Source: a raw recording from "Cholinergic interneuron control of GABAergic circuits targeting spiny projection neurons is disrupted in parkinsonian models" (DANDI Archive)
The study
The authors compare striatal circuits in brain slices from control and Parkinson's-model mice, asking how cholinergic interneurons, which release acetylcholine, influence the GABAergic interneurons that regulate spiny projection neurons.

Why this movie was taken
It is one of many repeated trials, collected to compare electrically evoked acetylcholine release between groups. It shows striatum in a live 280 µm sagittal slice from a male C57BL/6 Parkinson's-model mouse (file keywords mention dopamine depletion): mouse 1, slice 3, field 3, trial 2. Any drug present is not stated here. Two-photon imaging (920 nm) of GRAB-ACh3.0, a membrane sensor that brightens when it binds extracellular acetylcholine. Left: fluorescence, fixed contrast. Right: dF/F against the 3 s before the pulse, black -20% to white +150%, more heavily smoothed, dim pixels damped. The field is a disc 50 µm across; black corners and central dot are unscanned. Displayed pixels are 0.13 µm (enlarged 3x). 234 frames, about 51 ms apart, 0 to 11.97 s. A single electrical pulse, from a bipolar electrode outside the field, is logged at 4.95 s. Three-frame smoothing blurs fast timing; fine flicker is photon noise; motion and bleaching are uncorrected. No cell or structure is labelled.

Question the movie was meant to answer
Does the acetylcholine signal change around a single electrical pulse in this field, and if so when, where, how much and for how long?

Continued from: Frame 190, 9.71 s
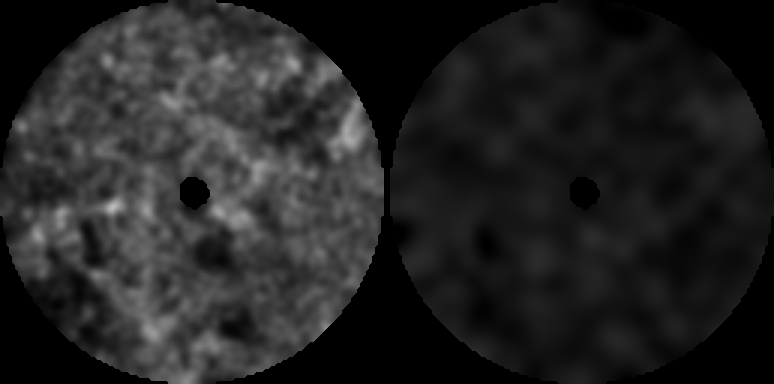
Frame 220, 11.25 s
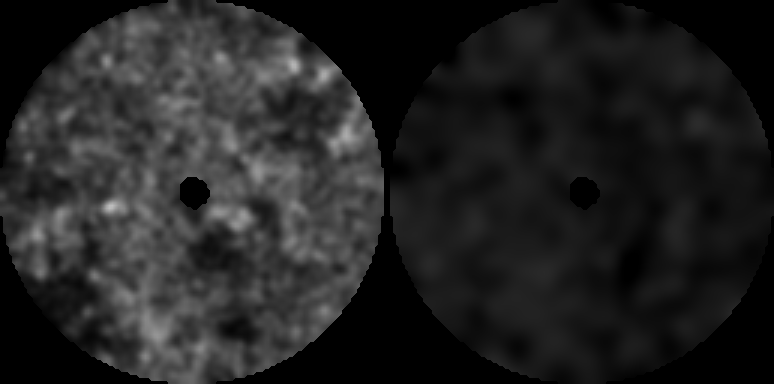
The striatal neuropil remains at rest to about 6.3 s after the pulse, with no renewed acetylcholine release that rises above the flicker. GRAB-ACh3.0 has settled about 6% below baseline, as slow bleaching would leave it. A small spot just below the centre brightens faintly at 10.94 to 11.05 s, but it lies at the sensor-poor gap, where little light makes dF/F noisy, and it is gone at 11.25 s. A dark streak on the lower right flank at 11.25 s is equally isolated, so neither shows a local change in transmitter.

The long quiet period makes the evoked response stand out as one brief, field-wide volley, mostly cleared within about 0.75 s, with a small tail of about 1.5 s and a local candidate near the lower rim that stayed raised until about 6.1 s. It left no lasting rise in acetylcholine. The band near 4 s has not recurred, so spontaneous release that large is probably infrequent in this patch. Its decay matched the evoked one, which favours release over an artefact, but one event cannot decide.

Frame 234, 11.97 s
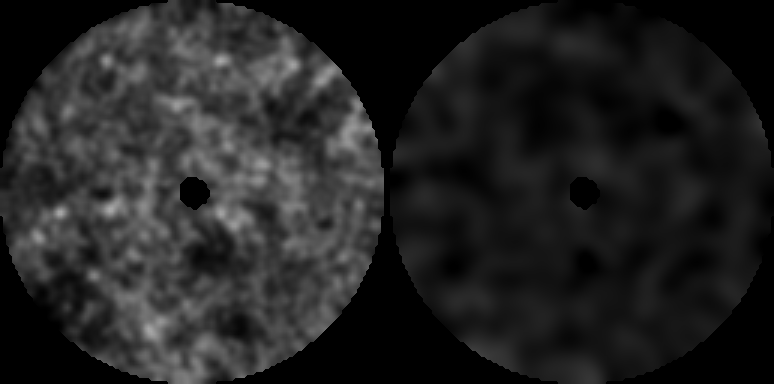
The striatal neuropil ends the recording at rest, about 7 s after the pulse, with no renewed acetylcholine release above the flicker. GRAB-ACh3.0 ends about 6 to 7% below baseline, where steady bleaching would put it. A faint brightening just below the centre at 11.87 s is gone by 11.97 s, so it does not count as release. The mottling looks coarser in the last frame, probably because smoothing has fewer frames to average there.

The pulse therefore evoked one volley: most neuropil rose about 65 to 85% within 0.1 s, then halved roughly every 0.15 s until a small, slower tail remained. Acetylcholinesterase, diffusion and sensor unbinding together could explain that decay; in other striatal slices, a drug that inhibits acetylcholinesterase prolongs this sensor's evoked signal (PMC13449880), so the enzyme is probably a major part of it. Neither the lower-rim site nor the band near 4 s visibly recurs, so both remain tentative, and one trial cannot show whether dopamine loss shaped this response.

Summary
Cholinergic axons release acetylcholine into striatal neuropil, GRAB-ACh3.0 reports what reaches the membrane, and acetylcholinesterase and diffusion remove it. The patch was mostly quiet until a slanting band, 8 to 13 µm wide, brightened by nearly 40% along its axis at 4.01 s, halved in about 0.15 s and faded by about 4.4 s. This was probably spontaneous local release. The pulse at 4.95 s then probably excited many axons together. The sensor rose across nearly the whole field, averaging about 70% at 5.03 s (65 to 85% in most central neuropil, 110 to 125% near the upper-left rim, about 55% on the right flank). It fell to half its peak by about 5.2 s and kept halving roughly every 0.15 s, strong and weak areas losing similar fractions. A small tail, about a tenth of the peak at 5.70 s, faded by about 6.5 s, and one patch near the lower rim stayed raised until about 6.1 s. The neuropil then rested until 11.97 s, sinking to about 6% below baseline at a steady pace that bleaching explains.

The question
Yes: this movie clearly shows an acetylcholine signal tied in time to the pulse. The field is at rest at 4.83 s, rises from 4.88 s (an apparent lead that smoothing can produce), and peaks at 4.98 to 5.03 s, about 65 to 85% in central neuropil. The response is nearly field-wide but uneven. Its main phase is over by about 5.70 s, and allowing for bleaching the signal returns to rest about 1.5 s after the pulse. Three other trials, one of them from a control mouse, show a similar peak time, halving time (about 0.14 to 0.20 s) and small tail. Exact onset, true peak and the meaning of fine regional differences are answered only partly, because of smoothing, scan order and noise. Single trials cannot show an effect of dopamine loss.

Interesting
1. The band near 4 s may be spontaneous release from one axon or a few neighbouring branches. Confidence is moderate: it occurred once, and nothing like it appeared in the three other trials examined, but it decayed at about the same pace as the evoked response while the tissue stayed still. In other striatal slices, firing of a single cholinergic interneuron can drive local dopamine release within its arbor (PMC10611775), so local cholinergic events are plausible. Longer unstimulated recordings, with tetrodotoxin and an acetylcholine-insensitive mutant sensor, would separate release from artefact.

2. A patch just right of the centre barely responds (10 to 15% at 5.14 s), and another near the upper-right rim hardly at all, although both are brighter than their surroundings at rest. They gain less light even in absolute terms, so extra background alone cannot explain them. They may hold autofluorescence or internal sensor in place of responsive membrane, or receive little acetylcholine. The weak response is fairly certain, but its cause is not. Saturating acetylcholine with acetylcholinesterase blocked would test sensor responsiveness, and staining for the vesicular acetylcholine transporter would map release sites.

3. The patch beside the lower-rim gap, 12 to 15 µm across and raised from 5.60 to about 6.1 s with two swells, could reflect repeated local firing after the main volley. Confidence is low to moderate: sideways movement of about 0.1 µm is too small to explain it, but a focus change is harder to exclude. Repeat trials, and recording cholinergic axon calcium alongside the sensor, would test it.

